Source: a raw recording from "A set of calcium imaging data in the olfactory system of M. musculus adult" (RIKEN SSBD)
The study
In vivo two-photon GCaMP imaging (Olympus FV1000) at several stages of the adult mouse olfactory system, comparing activity during nasal airflow with activity during odors at several dilutions.

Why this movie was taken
It is one trial of a concentration series (guaiacol and acetophenone dilutions, plus a blank) in a tracheotomized living mouse. The odor, guaiacol 1:2700, is inferred from the file label. GCaMP3 reports calcium in mitral/tufted cells, probably their dendrites in glomeruli (inferred). Artificial sniffing, one cycle per 0.6 s (inferred). No stimulus times are recorded; odor onset at about 55 s is inferred from other trials and unconfirmed here. Both panels show the same 493 x 24 µm strip, 0.66 µm per pixel before 3x enlargement. Top: gray fluorescence, fixed contrast, lightly smoothed. Bottom: dF/F against the mean of 48-53 s, 4 µm blur: black no change, red +30%, yellow +80%, white +150% or more, blue -25%, cyan -50%. 208 frames, 0.105 s apart, each the mean of 3 scans, cover 48.0 to 69.8 s of a 73 s recording. There is no motion or bleaching correction, so movement or drift can also change the colours.

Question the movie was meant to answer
Does calcium along this strip change during the trial or with the sniff cycle, and if so when, where and in which direction?

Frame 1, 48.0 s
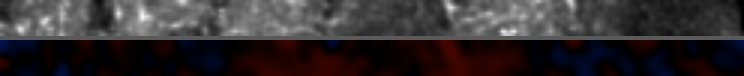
This strip probably crosses several glomeruli of the olfactory bulb, where sensory axons from the nose excite the dendritic tufts of mitral and tufted cells. In mice, each glomerulus collects axons from neurons expressing one odorant receptor, so an odor drives a particular set of glomeruli, while local periglomerular and short-axon cells can inhibit others. Many sensory neurons also respond to airflow pressure, so even clean air can deliver rhythmic input. Because the trachea is bypassed, the artificial sniff sets that rhythm, and the trial asks how guaiacol adds to, reshapes or suppresses it. Calcium entering active dendrites makes GCaMP3 brighter, though the sensor is slow enough to blunt each 0.6 s cycle.

The tissue is in its presumed pre-odor state. Bright, finely textured neuropil, probably packed dendrites, forms patches tens of micrometers wide separated by darker gaps that may be vessels or unlabelled cells around glomeruli. Two neighbouring stretches in the middle sit modestly above their own 48–53 s average, each roughly as wide as a glomerulus, while the rest stays near or slightly below baseline. That fits airflow-driven or spontaneous dendritic calcium, but one frame cannot separate this from drift or tell whether it follows the sniff.

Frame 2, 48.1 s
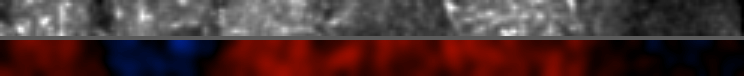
Calcium is probably rising together in the dendritic tufts of several glomeruli, while one neighbour moves the other way. Within 0.1 s the modest elevation in the middle spreads and strengthens across about 250 µm, crossing several neuropil patches, and the patch at the far end of the strip, beyond the dark gap, also climbs. Between them, a patch about 70 µm wide dips below its average, while the dim neuropil at the opposite end stays near baseline.

The dip ends close to the patch's own borders and the bright texture barely shifts, which favours glomerulus-specific activity over tissue movement, though a small focal shift remains possible. A shared rise this early, before the presumed odor, fits excitation by airflow. The dipping glomerulus could be at a different sniff phase, still clearing calcium from an earlier cycle, or inhibited by periglomerular cells. Only repetition every 0.6 s would tie these changes to the sniff.

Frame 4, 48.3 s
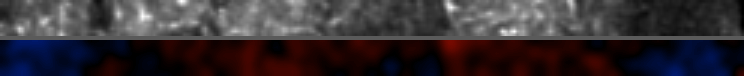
The mitral/tufted dendrites are probably leaving a brief calcium peak, with the glomeruli falling at different times. The patch beyond the dark gap falls first. It is already near its own average 0.1 s after its peak and clearly below it by 48.3 s. The broad middle stretch holds its elevation for that first 0.1 s, then fades to a weak, patchy remainder. The neighbour that had dipped returns to about baseline, so its low was brief. Different airflow phases, set by each glomerulus's sensory input and local inhibition, could stagger them this way.

The end patch drops from about 9% above average to 6% below within 0.2 s. GCaMP3 can follow that, since at 37 °C the purified sensor releases calcium with a half-time near 130 ms [PMC4630588]. Its bright spots dim in place, with no sideways shift beyond about 0.1 µm, so calcium leaving the dendrites remains the better reading, although a small focal shift cannot be seen this way. The dip in the dim neuropil at the opposite end is less secure because its signal is low.

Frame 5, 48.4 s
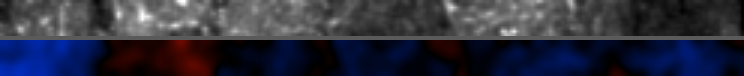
Mitral/tufted dendrites in most of the strip are probably between airflow-driven calcium peaks, while one glomerulus is nearing its own high out of step with the rest. The roughly 70 µm patch that dipped at 48.1 s is now the main stretch above its average. Its neighbour beyond the dark gap has sunk further below its own, and the broad middle has slipped from weakly raised to slightly low. The reversal takes about 0.3 s, half the inferred sniff cycle, which fits two glomeruli following opposite phases. The local boundary suggests differences in sensory input timing or in periglomerular inhibition rather than a signal spreading between them.

The end patch falls progressively over successive frames, so a single jerk is unlikely. However, its bright spots dim in place, and a slow focal shift could brighten one patch while dimming another. A return to the opposite arrangement near 48.7 s, and to this one near 49.0 s, would support sniff locking, though rhythmic movement could still mimic it.

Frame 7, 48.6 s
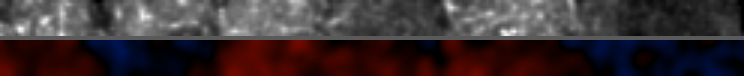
The mitral/tufted dendrites are probably starting another airflow-driven calcium peak. For one more frame most of the strip stays below its average. Then, in the final 0.1 s, the patch beyond the dark gap and the broad middle stretch rise together to modestly above it. Their shared rise comes about half a second after the similar one at 48.1 s, so the pattern has returned near the expected sniff interval. A near-simultaneous rise fits sensory axons delivering a common input rather than activity spreading from glomerulus to glomerulus.

The patch between them again goes the other way, though weakly. Its high had largely faded by 48.5 s, before its neighbours rose, so their rise cannot explain that first decline. A different airflow phase or earlier local inhibition could. One repetition supports sniff locking without proving it. The end patch's bright spots regain brightness in place, so rhythmic focal movement remains possible.

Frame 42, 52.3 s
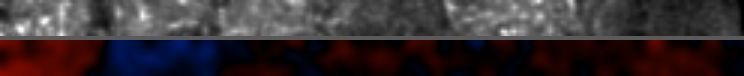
The glomeruli are probably still following the airflow rhythm, while the broad middle has slowly lost calcium signal before the presumed odor. The patch beyond the dark gap is high at 51.7–51.8 s, low by 52.0–52.1 s and high again by 52.3 s, matching the inferred 0.6 s sniff. Its 70 µm neighbour keeps the opposite phase: low, slightly raised around 52.0 s, then low again. That antiphase pairing, present at 48.1–48.4 s, now looks like a lasting property of the two glomeruli, perhaps reflecting sensory input timing or local inhibition.

The broad middle still peaks together with the end patch, but its cycle average has slipped by about 7–9% of baseline since 48.7 s, so its peaks barely clear zero. The end patch and the 70 µm patch show little change. Adaptation to the airflow or a slow change in inhibition could do this, as could bleaching or focal drift. Either way, a low middle later cannot be credited to the odor without allowing for this trend. The dim opposite end shares the rhythm weakly, swinging by about 5% either side of baseline.

The recurrence strengthens sniff locking. Bright texture stays within about 0.1 µm sideways, so any movement would have to be mainly in focus. Breathing through the trachea need not share the sniff's period.

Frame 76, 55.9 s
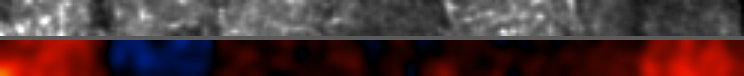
Guaiacol may now be reaching the bulb, because the dim glomerular neuropil at the opposite end has moved from near baseline to a raised level carrying a sniff-like rhythm. It climbs about 15% by 55.4–55.5 s, sinks almost to baseline by 55.7 s without going below it, then reaches 20–25% above average at 55.9 s. Odor-driven sensory input arriving with each sniff, with GCaMP3 still decaying between pulses, could produce this. The blank trial of this series shows no comparable rise in this glomerulus at this time, which favours the odor over a change in airflow. The low resting fluorescence inflates the percentage, so later sniffs must confirm it.

The adjacent bright patch, about 90 µm wide, stays below average from 55.3 to 55.8 s and only briefly recovers at 55.9 s. Its level had already been sagging for several seconds, so the dip is weak evidence for odor-evoked inhibition.

The end patch beyond the dark gap and its 70 µm neighbour keep their antiphase swing, the former now peaking higher, near 20%. The blank trial shows an even larger jump in that patch at about the same time, so its higher peak may report switched airflow or a trace of odor in the line rather than guaiacol.

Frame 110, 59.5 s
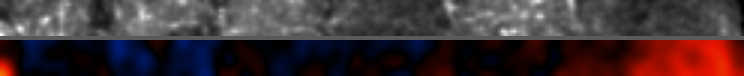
Guaiacol is probably driving the glomerulus in the dim neuropil tonically now, with each sniff adding a calcium pulse. It stepped up to about 43% above baseline at 56.6 s and to nearly 50% at 57.3 s, and has not returned to baseline since. In the present cycle it peaks near 43% at 59.1 s, falls to about 20% by 59.4 s and starts up again at 59.5 s. This supports the onset suggested at 55.9 s, with sensory input arriving faster than calcium and GCaMP3 recover. Its pulses now crest nearly 0.1 s after those of the broad middle, with which they had been in step, so the odor has probably changed its timing as well as its level.

The glomerulus beyond the dark gap still follows the sniff, but after its high at 55.9–56.5 s it has sunk to a lower mean: its peak barely reaches baseline and its trough, at 59.3 s, is about 17% below. In the blank trial the same patch stays raised over this period, so this fall probably reflects the odor, through lateral inhibition, weaker sensory drive or adaptation. The broad middle is also mostly below average, but it was already there before the odor and has hardly changed. The 70 µm neighbour keeps its antiphase timing.

The 90 µm bright patch no longer sits below average, and the stretch bordering the responsive neuropil has risen about 10%. The strip's extreme edge is raised too, as in the blank trial, so that rise is not specific to guaiacol.

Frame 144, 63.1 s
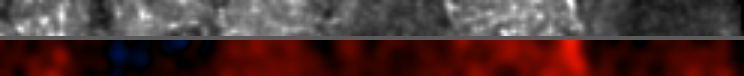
The glomerulus in the dim neuropil is probably losing its guaiacol drive, after one unusually strong sniff that many glomeruli shared. At 61.4 s its calcium reaches its highest level, about 67% above baseline. In the same sniff the end patch leaps from about 16% below average to 26% above, and the 90 µm patch rises too, while the 70 µm patch stays in its opposite phase. The synchrony points to a stronger shared input, such as a pulse of odor or altered airflow, rather than a build-up inside one glomerulus. The dim neuropil then drops sharply near 62.2 s, still pulses weakly with the sniff at 62.5 s, and is almost at baseline by 63.0 s. Odor ending explains this best, with GCaMP3 decaying behind it.

The 90 µm patch has become the more active one. It reaches about 25% above average at 61.9 and 62.5 s and stays mostly raised through the trough. Its border with the dim neuropil had been climbing since about 57 s, while the odor drive was still strong, so a slow odor response fits better than a rebound that starts when inhibition lifts. Two stronger guaiacol trials show the same slow rise, larger, and the blank does not, which argues against border movement.

The broad middle again swings to both sides of baseline, as does the patch beyond the dark gap, whose 70 µm neighbour keeps opposite timing. Their recovered peaks argue against bleaching as the main cause of the earlier lows. The strip's extreme edge no longer stays raised.

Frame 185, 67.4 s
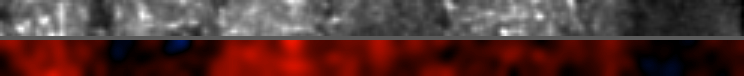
Guaiacol's drive has probably ended, leaving mitral/tufted dendrites mainly under airflow control. The glomerulus in the dim neuropil has lost its sustained elevation and now moves only a few percent around a level just below baseline, reaching baseline near the sniff peak. Weak inhibition after the odor could explain the slight low, but so could bleaching or drift in such a faint signal.

Its 90 µm neighbour no longer stays raised either, falling below baseline at 67.1–67.2 s and recovering about 0.1 s after the broad middle. Its bright edge falls too, so a lasting border shift is a less likely explanation for its earlier elevation, which fits a slow odor response that has since decayed.

The broad middle peaks near 20% above average and falls only to about baseline, so it now runs above its pre-odor level, perhaps as inhibition lifted. Slow drift may add to this, because the dark gap, which has almost no sniff rhythm, has also brightened by about 5% since 65.3 s.

The patch beyond the dark gap and its 70 µm neighbour keep their antiphase rhythm, so that timing does not depend on guaiacol. Movement is now an unlikely source: in an acetophenone trial of this series the end patch loses its rhythm almost completely during the odor while the 70 µm patch's grows nearly threefold, which a shift of the whole tissue would not do.

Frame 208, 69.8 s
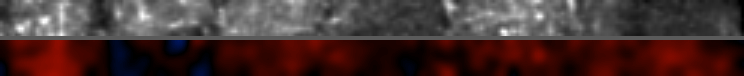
Airflow input probably still dominates these glomeruli as the record closes, with no sustained guaiacol drive left. Mitral/tufted calcium falls from a shared high at 69.2 s to a low across most of the strip at 69.5 s, then is raised again by 69.7 s, within one inferred sniff. The broad middle still peaks near 17% at 69.2 s, much as at 67.4 s. Its next trough dips slightly below baseline and its last pulse is weaker, near 9%, but one cycle is too little to call a decline.

The dim neuropil rises about 10% above baseline at 69.8 s, slightly after the broad middle peaks. The record ends on that frame, so this may be a single stronger sniff pulse or noise in a dim signal. Between pulses it lies no lower than its pre-odor troughs, which argues against much bleaching here.

The 70 µm patch still rises as its neighbour beyond the dark gap falls. That pairing, present before, during and after the presumed odor, fits fixed differences in input timing or inhibition. Small rhythmic focal changes could add to it, but cannot explain the dim neuropil's sustained rise, the clearest odor-like change.

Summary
Sensory axons carry airflow and odor signals into glomeruli, where they excite mitral/tufted dendrites, while local interneurons can inhibit or retime that activity. GCaMP3 reports the resulting calcium.

Throughout the record, modest swings recurred every 0.6 s across the strip, except in the dark gap. The 70 µm patch ran opposite to its neighbour beyond that gap (48.4, 52.3 s). The broad middle slowly sank by 7–9% before the odor.

From about 55.4 s, calcium in the dim neuropil climbed in sniff-like pulses, probably driven by guaiacol. It stepped higher at 56.6 s, stayed well above baseline, and peaked near 67% at 61.4 s in a sniff that also lifted the end patch and the 90 µm patch. It dropped sharply around 62.2 s and reached baseline by about 63.5 s. That sudden drop makes odor ending likelier than sensory adaptation.

Meanwhile the end patch first rose (55.9 s), then ran lower from about 57.4 to 61.2 s. The 90 µm patch rose slowly and was highest at 61.9–62.5 s. By 67.4 s rhythmic, airflow-like activity dominated again.

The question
Largely answered for this trial. Calcium-dependent fluorescence rose in the dim neuropil from about 55.4 to 62.2 s, with residual pulses until about 63.4 s. In single comparison trials of the same series this rise was absent in the blank and larger at guaiacol 1:900 and 1:300, so guaiacol is the likely cause. The end patch fell below average from about 57.4 to 61.2 s, whereas in the blank it stayed raised. Its brief rise near 55.9 s also occurred in the blank and is not specific to guaiacol. The broad middle was already low before the odor and rose above its earlier level afterwards.

All labelled stretches followed a 0.6 s rhythm, with the 70 µm patch delayed by about 0.25–0.3 s, close to half a cycle. During guaiacol the pulses in the dim neuropil peaked nearly 0.1 s after those of the broad middle; before it they coincided.

The rhythm is mainly activity: sideways motion was about 0.1 µm or less, and strong acetophenone abolished the rhythm in the end patch while enlarging it in the 70 µm patch. Proof still needs stimulus times, an airflow record and repeated trials.

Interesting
1. Two neighbouring patches kept opposite timing before, during and after the presumed odor, and before odor onset in every comparison trial opened. Their glomeruli may receive differently timed airflow input, or one may be delayed by inhibition. Confidence in the timing is high and in its cause low. Changing sniff rate, stopping airflow and imaging the sensory axons would separate these.

2. The strongest dim-neuropil pulse came at 61.4 s, just before the response fell, and the end patch and 90 µm patch jumped in the same sniff. Two stronger guaiacol trials show a similar late pulse at about the same time. A surge of odor or flow as delivery stops is more likely than a response growing within one glomerulus. Odor-sensor and flow recordings would test it.

3. The 90 µm patch and its border climbed slowly from about 57 s, peaked at 61.9–62.5 s, and had lost that elevation by 67.4 s. Stronger guaiacol made this larger and the blank lacked it, so a slow odor response is likelier than rebound or border movement. In other mice, glutamate signals onto mitral/tufted dendrites also include slowly building odor responses [PMC8059884]. Confidence is moderate. Repeats at several odor durations, with and without GABA receptor block, would show whether input or inhibition sets the pace.

